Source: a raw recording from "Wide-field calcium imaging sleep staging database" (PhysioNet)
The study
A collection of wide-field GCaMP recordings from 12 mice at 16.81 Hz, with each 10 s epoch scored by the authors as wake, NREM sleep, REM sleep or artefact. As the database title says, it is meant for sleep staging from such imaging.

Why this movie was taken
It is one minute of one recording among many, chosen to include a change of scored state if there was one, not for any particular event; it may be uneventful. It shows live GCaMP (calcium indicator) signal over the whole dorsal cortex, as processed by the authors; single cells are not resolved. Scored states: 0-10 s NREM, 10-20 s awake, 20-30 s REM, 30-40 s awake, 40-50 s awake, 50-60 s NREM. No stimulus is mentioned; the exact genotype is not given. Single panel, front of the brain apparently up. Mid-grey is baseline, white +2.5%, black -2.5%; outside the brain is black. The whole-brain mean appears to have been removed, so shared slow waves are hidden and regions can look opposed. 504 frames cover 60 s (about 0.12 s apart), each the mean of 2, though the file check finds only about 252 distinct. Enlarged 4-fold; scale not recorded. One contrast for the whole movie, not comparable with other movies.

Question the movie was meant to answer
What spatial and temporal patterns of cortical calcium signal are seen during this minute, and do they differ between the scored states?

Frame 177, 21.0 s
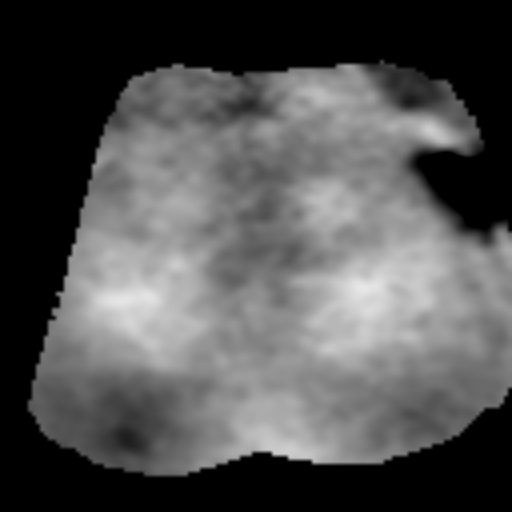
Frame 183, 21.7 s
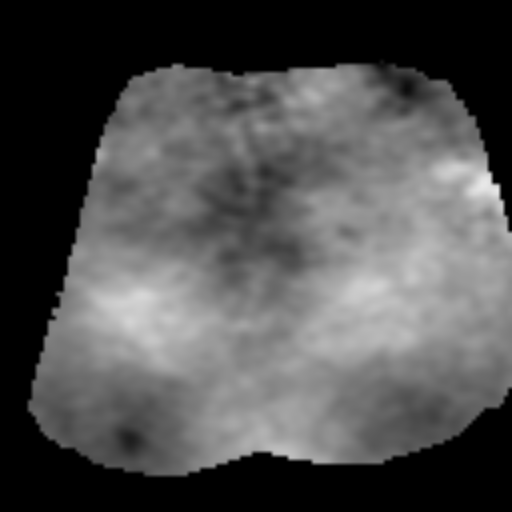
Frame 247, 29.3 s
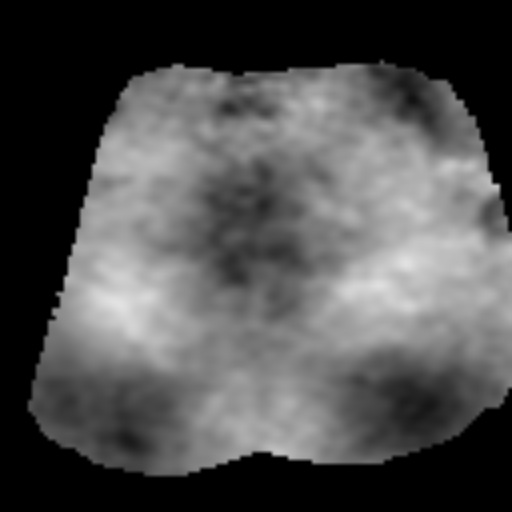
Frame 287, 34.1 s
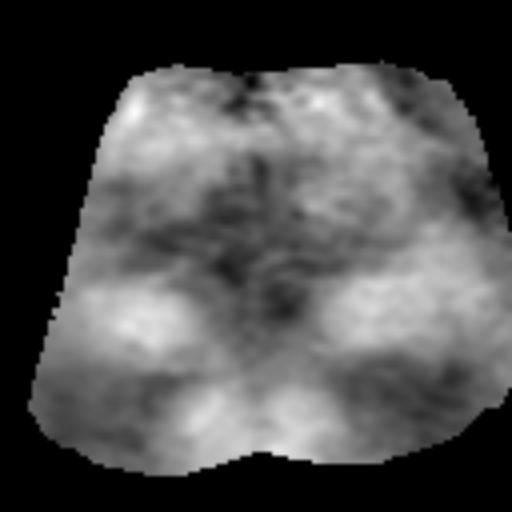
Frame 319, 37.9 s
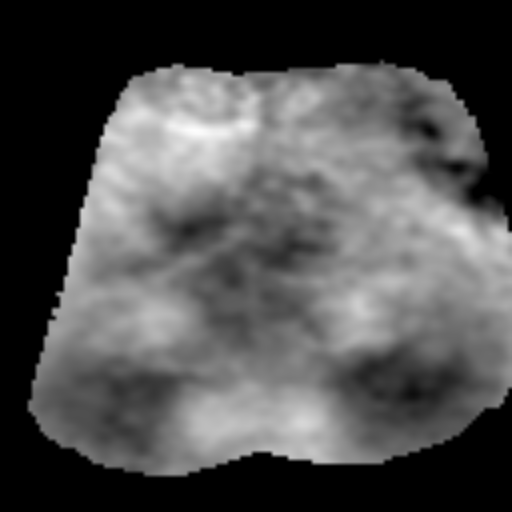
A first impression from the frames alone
One slowly evolving cortical configuration spans about 25 s and ignores both the wake-to-REM and REM-to-wake score boundaries. Frames: from about 17 s to about 41 s the cortex keeps paired somatosensory-parietal highs, a medial motor low, visual lows and a raised posterior midline. It only sharpens gradually, and its maps near 30.8-32.4 s, just after REM scoring ends, are at least as strong as those inside scored REM. Posterior midline activity peaks later still, at about 34-36 s in scored wake. Knowledge: REM normally follows NREM, and direct wake-to-REM entry is unusual in healthy mice. Inference: this may be a single episode (REM, an intermediate state or quiet wake) cut up by 10 s scoring. The largest reorganisation, near 33-34 s, may be the real exit. If so, the calcium map is a better segmenter than the labels, which matters for a sleep-staging dataset.

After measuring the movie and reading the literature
Cortical map edges differ from coarse sleep scores
One slow cortical calcium map lasts about 18 seconds and crosses both edges of an epoch scored as REM sleep, but its edges miss the scores by only about 4 seconds, which scoring in 10-second blocks would produce by itself.

What cannot be tested comes first. There is no EEG, EMG or haemoglobin signal in the record, so nobody can say from this movie whether the plateau is REM, an intermediate state or quiet wake, or how much of it is blood volume.

What is seen: from 15.7 s to 33-34 s the cortex of mouse Ms10 keeps one configuration, with parietal highs, a medial motor low, low visual cortex and a rising posterior midline. It crosses the scored wake-to-REM and REM-to-wake boundaries without an unusual change (42nd and 25th percentile), is strongest at 30-32 s, and its posterior midline peaks at 36.1 s. The block is about 18 s, not 25 s; from 34 to 42 s there is a decaying, altered form. Edge artefacts do not make it.

The simplest explanation is coarse scoring. The plateau occupies less than half of the epochs before and after scored REM, so majority scoring in 10 s blocks would give wake, REM, wake. The other two REM-to-wake movies agree: the map begins to leave its REM form 1-2 s (Ms5) and about 5 s (Ms3) after the score, so 3 of 3 exits fall within about half an epoch. The scoring rule itself is not given, so this is inference.

Several results speak against a strong sleep reading. The map resembles scored wake and early REM in another run of the same mouse (r about 0.7) but not that run's later REM (0.19), which instead resembles this movie's NREM. That other run also holds one map for 33 s over NREM, wake and REM, too long for rounding. Most mean-removed variance (63-93%) is slower than 0.1 Hz, so long-lived maps are to be expected; removing the brain mean can also make regions look opposed. Fast dynamics in the main movie step at neither 20, 30 nor 34 s. Hence the claim that the map is a better segmenter than the labels is unsupported, with map change averaging the 40th percentile at 9 scored boundaries.

Two of my own tests failed. A surrogate test (p=0.64) also missed an implanted 20 s plateau and is withdrawn. An apparent lag of map behind fast dynamics disappeared when onsets were compared with the same criterion: about 1-2 s in Ms5, reversed in Ms3. Only the late inversion in Ms5, at 41.5 s, remains.

Nearest known work, PMC9653484, already shows REM-like calcium maps building before scored REM, and PMC13474266 that discrete epochs blur transitions. What is left is one further example, in which direct wake-to-REM, described as much less common (PMC7758068), may be a product of epoch rounding. Rescoring the raw EEG/EMG at 1-2 s would decide.

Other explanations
A. Slow regional background that is not tied to state, carried across state changes. FOR: poor state-specificity within Ms10; fc11's run over three labels; 63-93% of variance below 0.1 Hz. AGAINST: map exits near REM offset in 3 of 3 events; only short runs in 1 of 1 all-wake movie. About 25%.
B. Labels wrong (the wake epochs at 10-20 or 30-40 s are really REM or intermediate sleep). FOR: wake-to-REM is described as much less common; fc11 also has N>W>REM labels with no map break at W>REM. AGAINST: rounding suffices here; visual cortex is low, unlike published REM. About 10%; untestable without EEG/EMG.
C. Residual haemodynamics as main source of the slow map. FOR: vessels dilate in REM and constrict on waking; vessel-like texture in Ms3. AGAINST: smooth bilateral areal pattern in fc10. Untested (no haemoglobin channels); could underlie any of the above.
D. Fixed label shift: Ms5 dynamics (0.3-1 and 0.5-1.5 Hz) start at 30.6-30.7 s, at the score, against it. Under 5%.
E. Edge artefact or decoding: block survives exclusion; frame differences show no exact repeats. Under 3%.

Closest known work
Nearest: PMC9653484 (opened in passages): widefield calcium with global signal removed; REM has high retrosplenial and visual and low motor activity, and REM-like patterns increase over the 20 s before scored REM. Same: REM-linked maps that do not start at the score; medial motor low and midline rise. Differs: visual is low here, and the boundaries are wake-to-REM and REM-to-wake. 
PMC13474266 (opened in passages): EEG/EMG; transitions are continuous, discrete epochs obscure them, scorers agree only moderately to poorly. Differs: no imaging.
PMC7758068 (opened in passages): awake-to-REM possible but much less common; blood volume reverses within seconds of waking.
PMC9941497 (opened in passages): vessel dilation from intermediate state into REM, constriction on waking.
PMC8192905 and PMC4792881 (abstracts only): pre-REM scoring and unsupervised EEG segmentation.
Left as new: only this example of a map crossing both edges of a single REM epoch scored from wake.

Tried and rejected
Map lagging fast dynamics at REM offset (my own first reading): fails, onsets are within about 2 s in Ms5 and reversed in Ms3; the dynamics onset itself depends on band (Ms5 at 1-3 Hz gives 39.3 s) and threshold (a 4 SD unsmoothed crossing in Ms3 gave 34.8 s; the sustained criterion gave 36.7-41.3 s). Surrogate test: failed its positive control. Plateau map as REM template: fails within the mouse. Fine-texture frame difference as a movement proxy: near flat in the main movie, cannot replace EMG. Edge artefacts, repeated frames and fixed label shift: rejected.

